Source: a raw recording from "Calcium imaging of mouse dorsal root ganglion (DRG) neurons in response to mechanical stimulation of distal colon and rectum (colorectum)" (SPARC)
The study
The authors keep colorectum, spinal nerves and DRGs (T12 to S1) connected ex vivo in 32–34°C Krebs solution, stimulate the colorectum mechanically (distension, mucosal shear) and then chemically, and image whole ganglia to find which sensory neurons respond and where they lie.

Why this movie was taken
It is one of many recordings across ganglia, mice and stimuli, not chosen for its content. It shows the L1 DRG of a male mouse, 18 weeks, zymosan group (treatment not explained in the record). VGLUT2 neurons express GCaMP6f (brighter when calcium rises); widefield. The file name indicates mucosal shear, fluid flow along the colorectal lining; "Lyr2" probably means a second focal layer. Only a small share of the neurons serve the colon. Top: fluorescence as deposited, reduced in size. Bottom: same field, aligned, each spot's rise over baseline relative to its surroundings (black none, white 4%), lightly smoothed; it hides field-wide changes, and movement, focus shifts or debris can light it up. Rings or crescents are probably dust. 175 frames, one kept in 12, about 0.2 s apart over about 35 s (timed from this mouse's other recordings); brief events can be missed. Stimulus onset and scale are not recorded.

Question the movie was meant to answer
Do any neurons in this ganglion change their calcium signal during colorectal mucosal shear, and if so, where and when?

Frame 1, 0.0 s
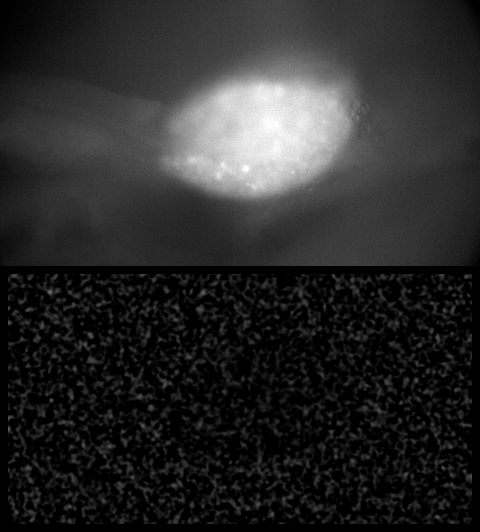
The L1 ganglion holds the cell bodies of sensory neurons whose axons split, one branch running out to the body and the other into the spinal cord. A few of them probably reach the colorectum through the lumbar splanchnic nerves; most serve skin, muscle or other organs. Fluid shearing the mucosa should deform endings in the colon wall, open mechanically gated channels and, if threshold is reached, send spikes toward the cord. In sensory neurons generally, spikes that invade the soma open voltage-gated calcium channels, so GCaMP6f should brighten within a fraction of a second and fade over roughly a second once firing stops. The experiment asks which somata do this.

For now the ganglion appears quiet. GCaMP6f fills the packed, oval cell mass, while the nerve trunk joining one end is faint. A handful of compact, soma-like spots stand out along one flank toward that trunk, but the baseline map shows no matching rise, only fine noise across tissue and background alike. Their brightness is therefore a resting feature: strong expression, raised resting calcium or simply sharper focus, since out-of-focus light blurs deeper cells. One frame cannot exclude steady firing already included in the baseline, or a ganglion-wide change.

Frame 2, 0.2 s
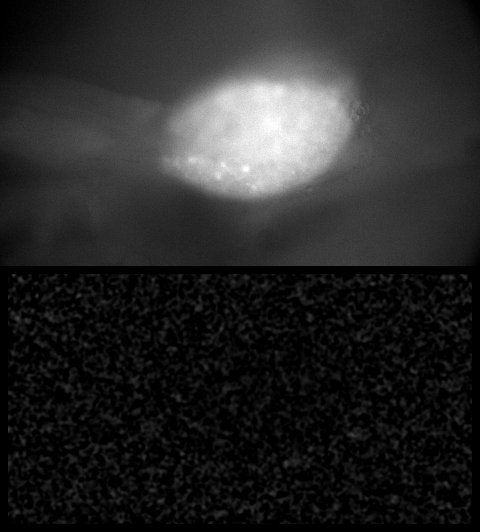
The ganglion stays quiet: no sensory neuron shows a calcium rise over these 0.2 s. The bright somata along the flank near the nerve trunk keep the same positions and much the same brightness, and the baseline map holds no soma-sized spot, only grain that is fainter than before. The grain covers ganglion, nerve and empty bath but is a little weaker over the ganglion, where more light makes the measurement steadier; that pattern is measurement noise, not calcium.

GCaMP6f should report a burst of spikes within this interval, so a neuron that had just begun firing strongly would probably have started to stand out. One or two spikes might not, because out-of-focus glow from the packed cells around it dilutes a small rise. Either the shear has not started, or any colonic afferents in this focal layer remain below threshold; without a recorded onset, the silence cannot separate these.

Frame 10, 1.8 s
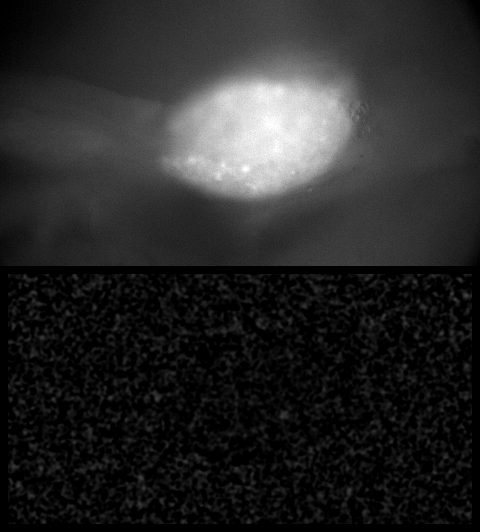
No sensory neuron shows a clear calcium rise over these 1.6 s. The bright somata near the nerve trunk hold their brightness without any matching rise in the baseline map. That fits a stable resting feature, though steady firing already included in the baseline would look the same.

One place deserves watching: deep within the cell mass, away from those bright somata, a faint soma-sized spot sits at the same position at about 1.6 and 1.8 s. It barely exceeds the grain, so I would not call it a response yet. If it is real, a neuron there may have fired a few spikes, its small calcium rise diluted by glow from cells above and below; chance noise could also produce it. A responding neuron should brighten further or decay smoothly in place, whereas noise should vanish or move.

The ganglion as a whole gives no sign that shear has begun to recruit afferents.

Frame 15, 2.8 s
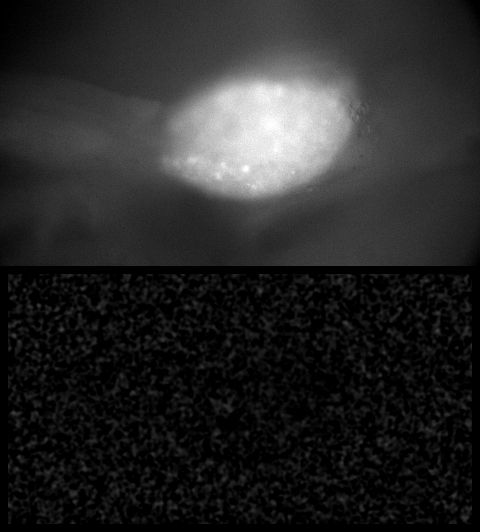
The weak candidate deep in the cell mass behaves somewhat like a real calcium transient: the soma-sized spot stays in place through 2.0 s, is fainter at 2.2 s and is lost in the grain by 2.4 s. Pure noise would be less likely to hold one position over several successive frames and then dim in order. If it is a neuron, it probably fired one or a few spikes, and the fade over about half a second would be its calcium being pumped out and buffered as GCaMP6f released it. The rise is still barely above the grain, so I would call it a possible, isolated event, and without a stimulus onset it could equally be spontaneous.

No other neuron joins it. By 2.8 s a faint light patch beside a darker one lies near the bright somata; such a pair suggests slight tissue movement or focus drift rather than firing. The ganglion otherwise remains quiet, with no sign of sustained afferent recruitment.

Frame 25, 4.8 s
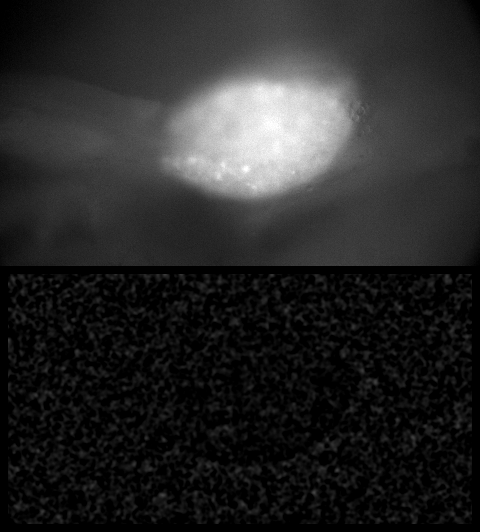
One neuron among the bright somata near the nerve trunk may have fired briefly, giving the clearest candidate so far. A compact, soma-sized rise is absent at 3.8 s, appears at 4.2 s, is stronger at 4.4 s and has nearly sunk back into the grain by 4.8 s. That fits a few spikes opening somatic calcium channels, followed by quick clearance; a neuron firing steadily under shear should have stayed bright.

Movement remains a serious alternative. These somata are sharply focused, so a small shift or focus change can mimic a rise, and this flank already showed a light-dark pair at 2.8 s. By 4.8 s faint patches also lie along the ganglion's opposite margin and beside the debris there, which suggests the tissue moved slightly. A repeat at the same soma without edge changes would favour firing. The earlier candidate deep in the cell mass does not return, and there is no sustained or group recruitment.

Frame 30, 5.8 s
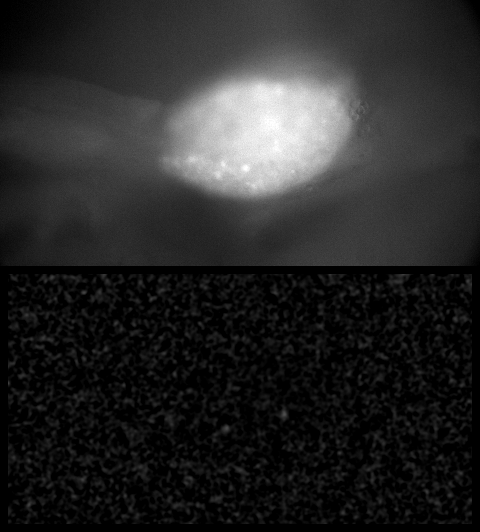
Two neurons raise their calcium, and each is probably repeating an earlier rise, the best evidence of firing so far. The first, among the bright somata near the nerve trunk, is the soma that rose at 4.2 to 4.8 s: its compact spot returns at 5.2 s, holds its place through 5.4 and 5.6 s, and dips at 5.8 s. The second lies deeper in the cell mass, at the site of the weak candidate of 1.6 to 2.2 s; it is barely visible at 5.4 s, clear by 5.6 s and brightest at 5.8 s.

Tissue movement now explains less, because each spot recurs at its own site, their time courses differ, and the faint margin patches of 4.8 s are gone. A local focus change at the sharply focused first site remains possible. Each neuron probably fired a short burst, with spikes admitting calcium into the soma. The rises reach only a percent or two, probably diluted by out-of-focus glow.

Near-coincidence could mean shear is starting to recruit afferents, but two cells that fire intermittently on their own would look the same, and their earlier rises favour that.

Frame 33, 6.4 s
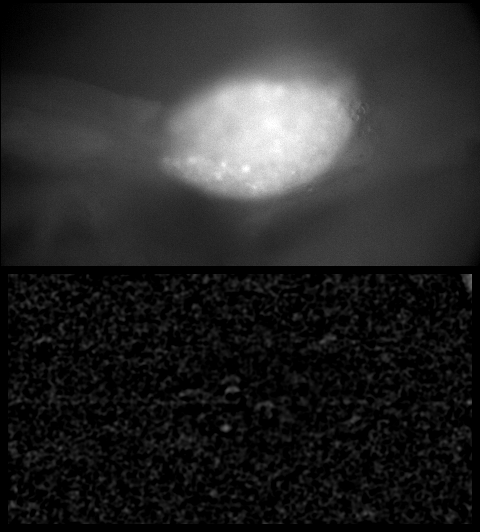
The neuron among the bright somata near the nerve trunk keeps its calcium raised: after the dip at 5.8 s its compact spot recovers at 6.0 s, stays clear at 6.2 s and is still there at 6.4 s. More than a second above baseline suggests repeated spikes, each adding calcium before the last is cleared, rather than one brief burst. The deeper neuron behaves differently: its spot weakens at 6.0 s and is lost by 6.2 s, as expected if it fired briefly and then cleared its calcium.

From about 6.0 s the ganglion also shifts, since crescents and streaks, probably dust or fixed camera pattern, appear as the field is realigned; I would not count them as neurons. Movement alone explains the first soma poorly, because it began to rise before the shift and its equally sharp neighbours show no rise. In this mouse's distension recordings a similar shift comes in four growing steps, as graded pressure would give, so a pull transmitted from the colon is likely. The shift may therefore mark the start of flow, in which case both neurons were already firing before it.

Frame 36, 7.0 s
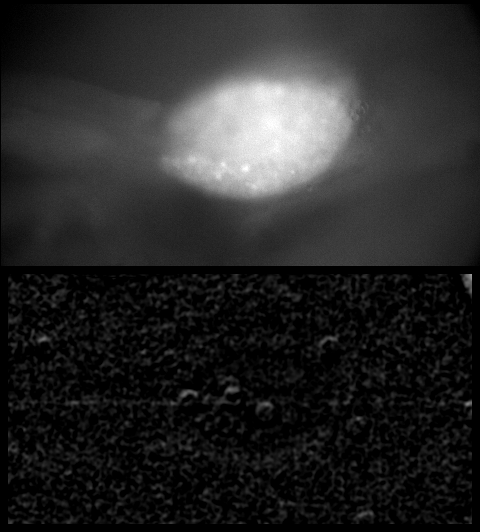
The neuron among the bright somata near the nerve trunk has probably stopped firing and cleared its calcium: its compact rise weakens at 6.6 s and is lost in the grain at 6.8 and 7.0 s. After about 1.4 s above baseline, that fade fits channels closing while pumps and buffers lower calcium and GCaMP6f releases it. A signal this close to the grain will seem to end before calcium has fully recovered. If shear is driving the cell, it gave a short burst rather than sustained firing, but spontaneous activity remains possible.

The tissue keeps shifting: crescents sharpen over ganglion and bath alike, so they are dust or camera pattern rather than cells. The soma's rise disappears as these grow, so simple sideways movement is a poorer explanation for it, although a focus change could still have raised or hidden it. No other neuron joins in, so there is no sign of group recruitment.

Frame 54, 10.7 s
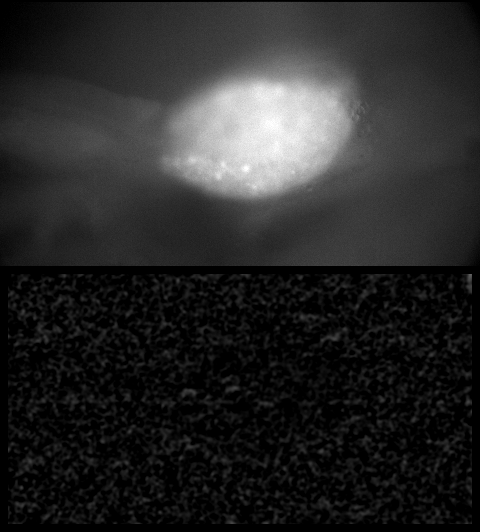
No sensory neuron shows a convincing calcium rise over these 3.7 s. The neuron among the bright somata near the nerve trunk does not resume its rise, and the deeper one does not convincingly return. One compact patch at the ganglion's far margin, clearest at 7.6 s, might pass for a soma, but it becomes a ring by 8.9 s and fades with the other crescents, so it is probably dust.

The tissue remains displaced: the crescents stay strong through 9.3 s, weaken from 10.1 s and are still present at 10.7 s. The map is therefore not yet clean, and a small rise could hide in it, but a burst like those before 6.6 s should still stand out at its own site. The lack of one suggests that calcium in those cells has returned near baseline. If the shift marks flow along the colon, any colonic afferents here are below threshold, have adapted, or fire too sparsely to rise above the glow of surrounding cells, and the two cells active beforehand were probably firing on their own.

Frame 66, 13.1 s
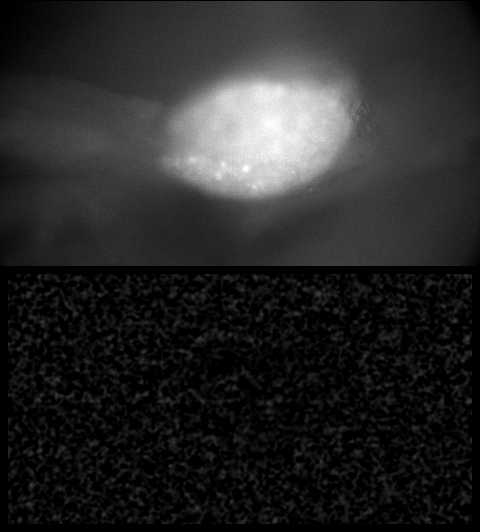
The ganglion stays silent: no sensory neuron shows a soma-sized calcium rise over these 2.4 s, and none of the earlier candidates returns. The bright somata near the nerve trunk look unchanged, so their strong fluorescence remains a resting feature.

The tissue now settles back to its starting position: faint crescents are still there at 11.1 s, flicker until 12.3 s and are lost only by 12.7 to 13.1 s. They keep their arc shape and fade together, as dust or camera pattern would, whereas separate neurons should each brighten and decay on their own schedule.

About six seconds have now passed since the last probable firing. If flow began with the shift at 6 s, any colonic afferents in this focal layer are not firing in a sustained way: they may have adapted, or fire too few spikes to show through the surrounding glow. If the shift had another cause and flow has not begun, this is simply a resting ganglion. Either way, the earlier rises were probably spontaneous, since they started before the shift.

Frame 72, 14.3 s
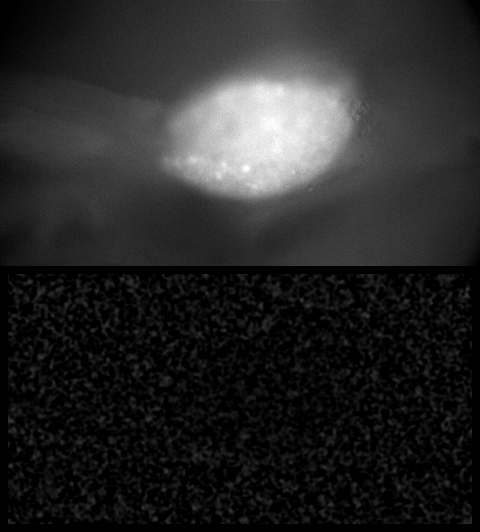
No sensory neuron shows a convincing calcium rise over these 1.2 s, and none of the earlier candidates fires again. The bright somata near the nerve trunk keep their resting fluorescence. A faint smudge at the ganglion's edge around 13.5 to 13.7 s barely exceeds the grain and is gone by 13.9 s. It lies where slight movement could light the margin, so I would not count it as a cell.

The crescents no longer clutter the map, so this silence is easier to trust. A repeat of the burst at 5.2 to 6.6 s should therefore show. Its absence argues against sustained firing in this focal layer, but sparse spikes remain possible, and if the shift at 6 s did not mark flow, the stimulus could still be to come.

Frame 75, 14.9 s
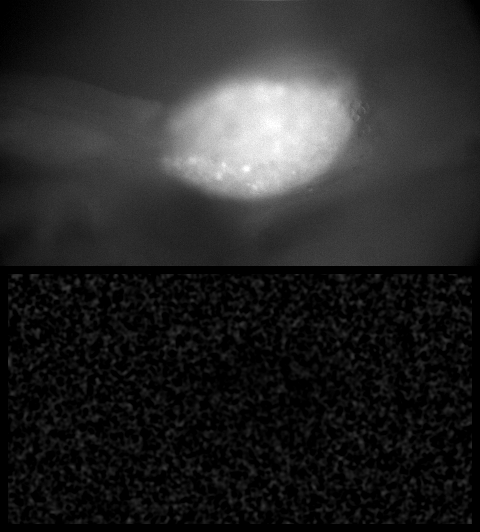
The ganglion remains silent: no sensory neuron shows a calcium rise distinguishable from the grain over these 0.6 s, and neither the soma near the nerve trunk nor the deeper candidate fires again. The bright somata keep their resting fluorescence, and the baseline map shows only grain that reshuffles from one frame to the next, without a soma-sized spot that builds and then decays in place.

The tissue is also steady, with no crescents or margin patches, so a renewed burst like the one at 5.2 to 6.6 s should be visible. The quiet since then now exceeds eight seconds, far longer than GCaMP6f needs to recover after a short burst, so lingering calcium or slow indicator kinetics cannot explain the lack of new rises. Any colonic afferents in this focal layer are probably at rest or firing only isolated spikes. If the shift at 6 s marked flow, they have stayed quiet or adapted through it; without a recorded onset, a stimulus yet to arrive cannot be excluded.

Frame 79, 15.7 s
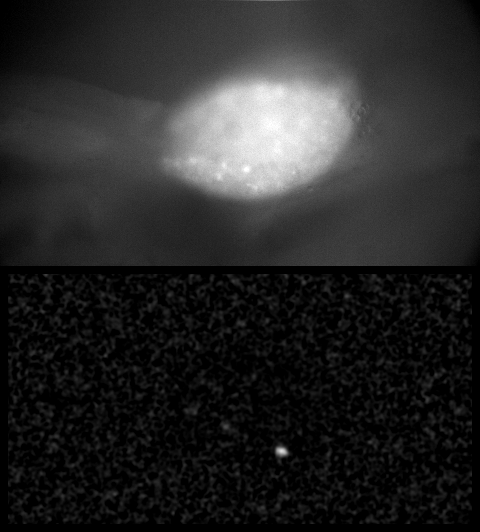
A sensory neuron is now clearly firing, the strongest response so far. It sits along the same flank as the bright somata but farther from the nerve trunk, and it is a different cell from the earlier candidates. Its soma is indistinguishable from the grain at 14.9 s, faint at 15.1 s, then brightens in place at each step to 15.7 s, reaching roughly 3 to 4% above baseline. GCaMP6f should peak within about 0.1 s of a single spike, so a climb lasting 0.6 s probably means a train, each spike admitting calcium before the last load is cleared.

Movement is a poor explanation, because the spot has no dark partner, no crescents appear and equally sharp neighbours do not brighten with it. A faint patch among the bright somata, present at 15.5 and 15.7 s, lies within about a quarter of a soma width of the neuron that fired at 4.2 to 6.6 s, so that cell is probably starting again, though it barely exceeds the grain. The abrupt start after a long silence comes some nine seconds after the tissue shift, so it does not look like an immediate answer to flow starting then; flow strengthening, a slow recruitment or a spontaneous burst would all fit.

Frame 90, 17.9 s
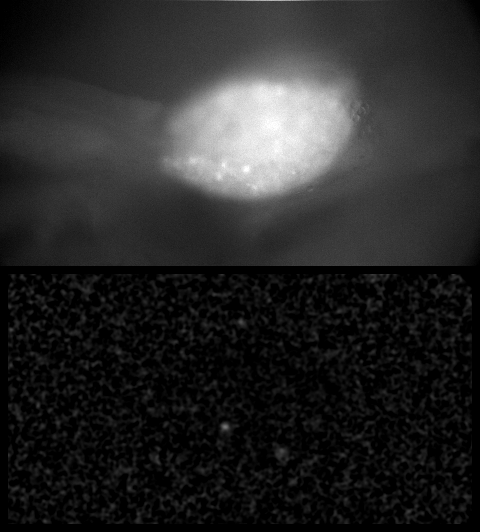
The strongly firing neuron peaks and then recovers. Its calcium rise stays near the top of the scale from 16.1 to 16.7 s, is slightly weaker at 16.9 s, then falls steadily until only a faint trace remains at 17.9 s. Spikes probably kept calcium entry in balance with clearance for somewhat under a second. Firing then stopped or thinned out, and pumps and buffers gained the upper hand. The decline lasts about a second, as expected after a train; display clipping could hide detail at the peak.

The weak patch among the bright somata is now clearly active too, and its position makes it most likely the neuron of 4.2 to 6.6 s firing again. It nearly disappears at 16.1 to 16.3 s but returns in place, wavers, and is clearest at 17.9 s as the first cell fades. Their opposite trends argue against a shared movement or focus change. A cell that was already firing before the shift of 6 s, and now fires again, may be intermittently active by itself; shear acting on both cells remains possible. A faint spot near the opposite margin at 17.9 s is too close to the grain to count.

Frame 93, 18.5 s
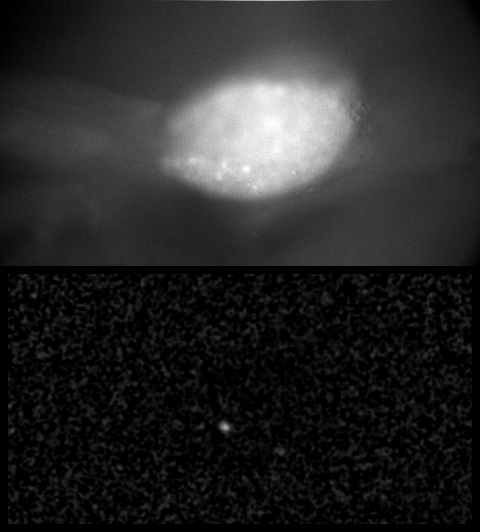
The second neuron, among the bright somata near the nerve trunk, is now clearly firing. Its calcium rise strengthens in place from 17.9 through 18.3 s and is still high at 18.5 s, at roughly 3% above baseline. After more than two seconds of weak, wavering signal, this probably means that sparse spikes gave way to a train, with calcium entering faster than it was cleared and entry and clearance now nearing balance. Its sharp neighbours stay flat and no crescents appear, so movement explains it poorly.

The first neuron, farther from the trunk, continues its recovery to a bare trace by 18.5 s, as expected when pumps and buffers finish clearing calcium after firing stops. The faint spot near the opposite margin is gone by 18.1 s, so it was probably noise.

The two strong phases are about two seconds apart. Shear reaching separate receptive fields, or cells with different thresholds, could produce such staggering, but so could independent spontaneous bursts.

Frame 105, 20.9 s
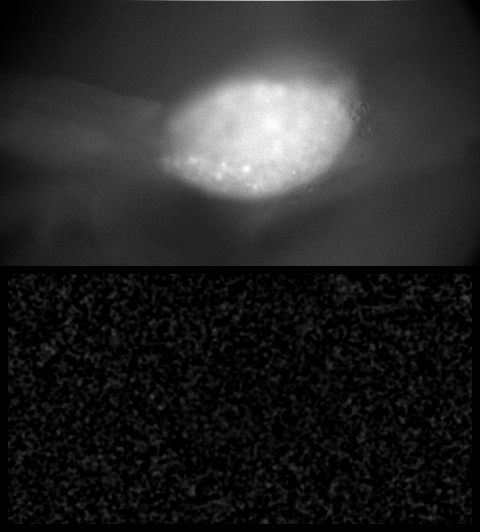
The second neuron, among the bright somata near the nerve trunk, has stopped firing or slowed sharply, and its calcium is returning to baseline. Its rise is already weaker at 18.9 s, faint at 19.3 s, a bare trace at 19.7 s and lost in the grain by 20.1 s. A smooth decline over little more than a second, in place, resembles the first neuron's recovery and fits clearance by pumps and buffers with little new entry. The balance of entry and clearance I inferred at 18.5 s was therefore brief, at most a few tenths of a second near the peak.

The first neuron's last trace also goes, and no third cell takes over. Both cells gave bursts rather than sustained discharge. If shear is still flowing, they have probably adapted; a short or changing stimulus, or spontaneous bursting, would look the same. Faint smudges at 20.9 s lie outside the cell mass, so they are not neurons.

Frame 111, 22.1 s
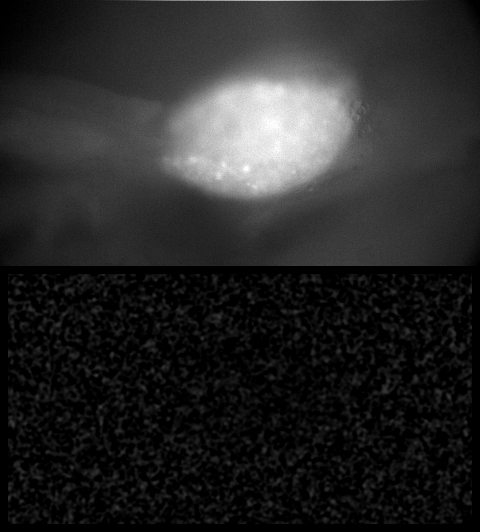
The ganglion has gone quiet again: no sensory neuron shows a convincing calcium rise over these 1.2 s. Neither of the two cells that fired strongly, the one farther from the nerve trunk and the one among the bright somata, resumes its rise, so both have stayed near baseline since their bursts. The deeper site active before 6 s does not return either, and the bright somata keep their resting fluorescence. A very faint spot at another point deep in the cell mass, around 21.5 to 21.7 s, barely exceeds the grain and would need a repeat before I call it a neuron. Isolated spikes could still be lost in the glow of neighbouring cells.

A thin, faint, curved streak over the nerve trunk side, outside the cell mass, holds its place at 21.9 and 22.1 s. Its shape resembles the earlier crescents, so slight tissue movement is probably resuming; calcium in axons is unlikely to show so sharply in this blurred nerve. If movement grows, new spots will need more caution. Continued silence fits adaptation, a stimulus that has ended, or the gap between spontaneous bursts.

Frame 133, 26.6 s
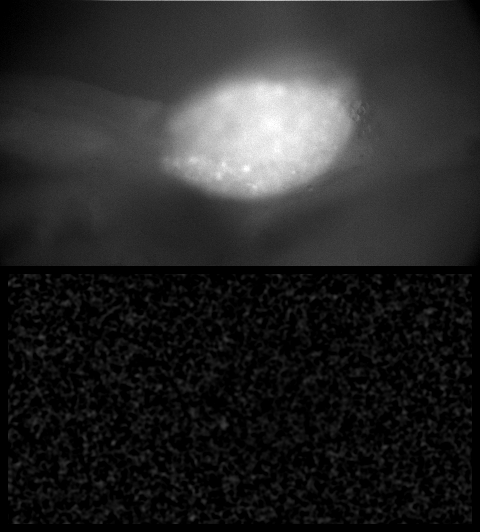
One neuron in the cell mass, a little deeper than the brightest soma on the flank, probably fired a short burst. A compact, soma-sized rise emerges at about 23.9 s, peaks at a little over 1% between 24.3 and 24.5 s and sinks back by 24.9 s. Building and decaying in one place over about a second, it behaves like calcium entering with a few spikes and then being cleared, and the rise survives when the tissue's own drift is removed. It is a new cell, well away from the site near the trunk and from the deeper site active before 6 s.

By 26.6 s a fainter spot lies among the bright somata near the nerve trunk, beside the place where a neuron fired before but about half a soma width deeper. It barely exceeds the grain, so it needs to grow or persist before I call it firing, and it may belong to an adjoining cell.

The streak over the nerve is lost by 22.9 s. The tissue still drifts by a small fraction of a soma width until about 24 s and then returns, too slow and too slight to explain a one-second rise. Scattered, brief activity fits sparse or spontaneous spiking better than sustained recruitment by shear.

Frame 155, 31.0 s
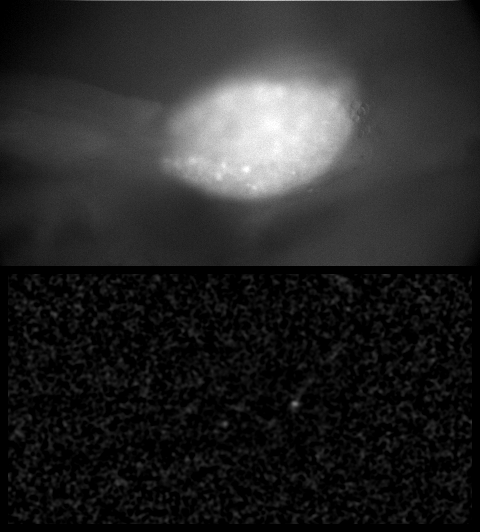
A neuron among the bright somata near the nerve trunk is probably firing in a long, weak discharge. Its faint spot from 26.6 s strengthens by 27.4 s, wavers at 28.0 s, and stays in place through 31.0 s apart from a dip near 30.6 s. It is centred about half a soma width from the cell that fired there before, so it is more likely an adjoining neuron than the same one, although overlapping somata blur the distinction. Holding calcium above baseline for over four seconds requires repeated spikes at a low rate, because clearance in other cells took little more than a second; slow focus drift could also lift a sharp soma.

A second neuron, deeper and farther from the trunk, shows a small transient: it emerges at about 27.0 s, peaks at 27.4 s, lingers as a trace to 28.4 s and is lost by 28.8 s. It then rises again from 30.6 s and is clear at 31.0 s. A repeat at one site favours firing in separate bursts. The faint streak leading from it could be its process, but an arc in the bath at 31.0 s suggests slight movement. Shear could drive both cells, as could independent spontaneous firing.

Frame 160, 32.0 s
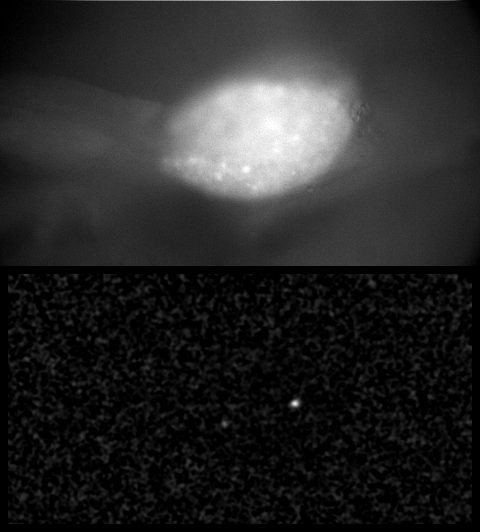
The deeper neuron, farther from the nerve trunk, is now firing strongly. Its calcium climbs in place in two steps, quickly to 31.2 to 31.4 s, level until about 31.8 s, then up again to near the top of the scale by 32.0 s, and its soma now stands out faintly in the fluorescence itself. The pause suggests that entry and clearance briefly balanced before spiking sped up or resumed, so the cell is probably discharging a train of changing rate rather than a few spikes.

The streak leading from it fades by 31.4 s along with the arc in the bath, so I withdraw the idea that it was the cell's process; it was probably a movement trace. The soma brightens while those traces disappear, which makes movement a poor explanation.

The neuron among the bright somata near the trunk holds a weak rise, extending its discharge past five seconds, probably at a low rate. Both cells being active together would fit a shared drive such as shear, but their different strengths and onsets also allow independent firing.

